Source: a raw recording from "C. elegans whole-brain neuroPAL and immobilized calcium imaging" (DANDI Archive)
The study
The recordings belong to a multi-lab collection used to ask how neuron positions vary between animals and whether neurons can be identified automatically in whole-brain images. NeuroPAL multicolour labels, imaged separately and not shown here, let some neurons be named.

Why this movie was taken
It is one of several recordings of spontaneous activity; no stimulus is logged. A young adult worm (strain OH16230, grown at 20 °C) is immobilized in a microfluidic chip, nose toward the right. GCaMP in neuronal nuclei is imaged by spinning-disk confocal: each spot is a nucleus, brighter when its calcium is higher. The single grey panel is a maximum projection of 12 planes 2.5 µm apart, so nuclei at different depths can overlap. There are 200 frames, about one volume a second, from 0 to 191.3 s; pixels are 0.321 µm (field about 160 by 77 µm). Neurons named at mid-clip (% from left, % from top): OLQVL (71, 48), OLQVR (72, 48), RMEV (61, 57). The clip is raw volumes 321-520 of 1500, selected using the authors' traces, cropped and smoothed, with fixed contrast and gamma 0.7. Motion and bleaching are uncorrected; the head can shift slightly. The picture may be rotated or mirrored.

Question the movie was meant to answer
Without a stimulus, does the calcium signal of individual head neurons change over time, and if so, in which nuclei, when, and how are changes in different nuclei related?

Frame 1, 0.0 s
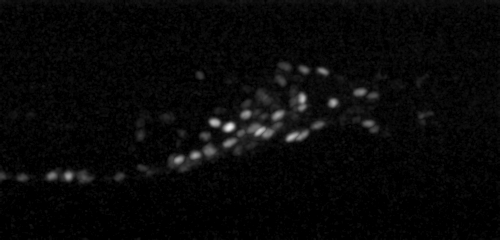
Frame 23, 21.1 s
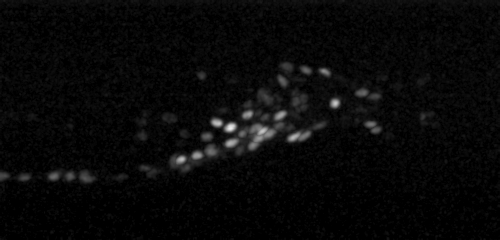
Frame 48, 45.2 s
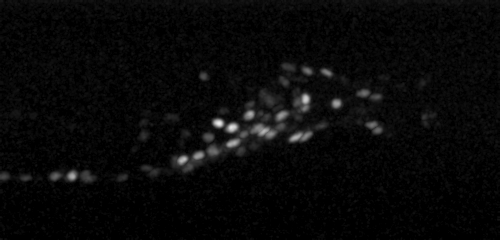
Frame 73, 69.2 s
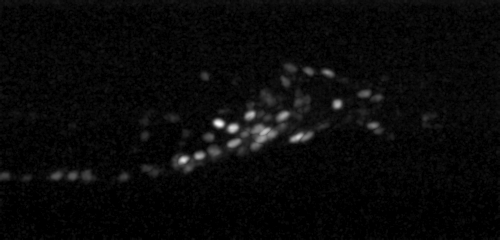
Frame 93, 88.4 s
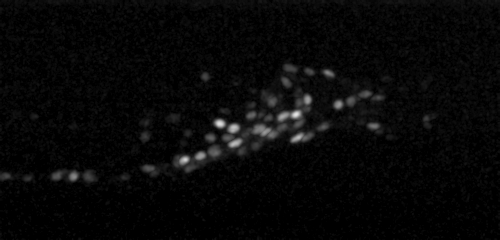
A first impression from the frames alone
The head oscillator seems to change partners after the global switch. Seen: in the peaks at 0, 37-54 and 98-104 s the strongest anterior nucleus has a visible partner just below it. In the later peaks (120-131, 169-174 and 191 s) the strongest nucleus is bright again but the lower partner is nearly dark. A dorsal nucleus farther back, not visible before about 118 s, is instead brightest near 120-130 s and at 191 s, with only weak signal near 170 s. Inference: the network state may decide which neurons follow the oscillator, so the same leading cell drives a different motor set. The notes describe the dorsal cell's timing but not the partner's loss. The partner still follows the peak about 10 s after the switch, so the loss is delayed and may reflect adaptation or slow modulation rather than direct gating.

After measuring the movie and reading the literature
A pulsing head neuron loses a companion cell
In one immobilized worm, a neuron that pulses throughout the clip kept pulsing, while a neighbour that had brightened with it stopped about 20 seconds after a brain-wide switch, and another, previously dark cell brightened with two of the three later pulses.

What could not be tested comes first. The movie is a projection of 200 of 1500 volumes, so single-plane traces, cell names and other bouts are missing, and the one test for the lost follower in a second animal came out negative.

What is seen is clear. A nucleus in the upper anterior group pulses through the clip. The nucleus just below it brightens with 3 of 3 of its rises up to 100 s and with 0 of 3 after 117 s, although the later pulses are as large (sizes). The loss falls between about 104 and 112 s, some 20 s after the global switch at 88 s. A dorsal cell farther back follows 0 of 3 early rises and 2 of 3 late ones; it misses the one near 172 s. The oscillating spot keeps its position and size.

Could the processing have produced this? Gamma, registration and bleaching could not: the oscillator does not fade, and crosstalk would make the lower cell brightest when it is darkest. Projection could. The lower cell's resting signal and an adjacent nucleus fade together, as expected if they left the sampled depth. At matched lateral position the lower cell is still missing (92 early, 0 late), which argues against this but does not measure depth. The clip was also chosen for large shared changes, so a switch near any change is expected.

The interpretation is only partly supported. The lower cell follows best just after the switch and does not return during the partial reversal at 120-132 s, so the state does not gate it directly. A slow process is possible, but one event cannot separate delay from coincidence. The dorsal cell appears with a dip of the switch nucleus, decays slowly, and its coupling from 133 s on is not significant (p 0.28). No cell is shown to drive another and none is named as motor.

A second animal, rec_16013636, supports only the gain. A cell in a similar relative position follows 4 of 6 oscillator rises when named AVAL is high and 0 of 7 otherwise. Correspondence is by position. Partner changes look common: in four movies, 0 of 12 nuclei active in both states keep a follower in both, though without a chance control.

The nearest paper opened, PMC7014571, already describes head oscillators with synchronous partners, nested in and altered by command state. What remains as new is the particular sequence in one worm. The source paper could not be opened. I judge it a well-measured new case of a known kind.

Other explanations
1. Independent inputs, not coupling (about 20%). A and B coincided three times and then B's own drive stopped. For: few events, gain 0.19-0.67. Against: r 0.77-0.99 in each early episode.
2. B left the sampled depth (about 20%). For: B's resting signal and the adjacent L1 both fall to about zero; the movie is a projection. Against: at matched registered position (early shift 1.1,4.9 against late 0.6,4.7) A is as bright (156, 184) but B is 92 and then 0, so return of the lateral drift does not bring B back; A and 286,82 keep their brightness. Lateral shift does not measure depth, so not excluded.
3. C is tied to the reversal-end-like dip of the switch nucleus rather than to A (about 30% for C alone). For: onset at 118-122 s with the dip; no response at 172 s. Against: rises at 184-191 s with no dip.
4. Late A is another nucleus overlapping in projection (about 7%). Against: same centre and size.
5. Crosstalk or bleaching: rejected; B is near zero when A is at its brightest, C is about 54 px away, and A does not fade.
(The rivals overlap; B and C may have different causes.)

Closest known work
Nearest: PMC7014571 (Kaplan 2020; passages opened). Same: immobilized whole-brain imaging; head oscillators (SMD) with synchronous partners (SMDD-RMED; SMDV-RMEV-VB01) and antagonists, changed by forward/reverse command state. Differs: partners are pooled over forward states; the passages read do not follow one partner dropping out after a switch.
PMC12350842 (passages opened). Context-dependent, changing coupling in C. elegans; cites Atanas et al. for 20-30% of neurons changing encoding between halves of a recording. Differs: model-level.
PMC13661047 (passages opened). SMDD and SMDV clusters, faster than AVA/RME; no partner loss in the passages read.
PMC4854516 (abstract only). Modulated RME undulatory activity.
Left as new: only the particular sequence, a follower lost about 20 s after the switch with the oscillator's pulses undiminished (1 event, 1 animal).

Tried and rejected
Against or uninformative:
- 16013636: the nearest lower neighbour of the oscillator (199,100) shows no steady coupling to lose (r 0.50 at frames 0-14, 0.00 AVA-low, 0.12 AVA-high). No replicate of B's loss.
- Coupling changes across a switch are common: a scan found 25, 25, 34 and 10 unique pairs losing coupling in the four movies, many led by state-switching cells; only the top 14 per movie were printed, A-B not among them.
- Using one rule in all four movies, 12 nuclei fluctuate in both PC1 states; 0 of 12 keep any follower (r > 0.6) in both. This has no chance control, so some followers are accidental, but it makes partner change look ordinary.
- 16013643, named cells: SMDVL-RIVL r 0.94 AVA-on, 0.88 off; SMDVL-SMDVR 0.84 on, 0.44 off, -0.65 in the last off period. Different cells, few cycles.
- NMF unmixing of A and B mixed the components; replaced by fixed templates. The fixed templates can clip a faint B to exactly 0: a residual of 7.8 against a background of 3.7 remains at B late, so B is very dim, not proved absent.
- A second late follower of A, (272,101): high-passed r 0.19 early, 0.60 late. Thus C is one of two among 52 nuclei.
- In 16013636, (229,100) also correlates with the oscillator when AVA is high (r 0.62), so C's counterpart is not unique by that looser measure.

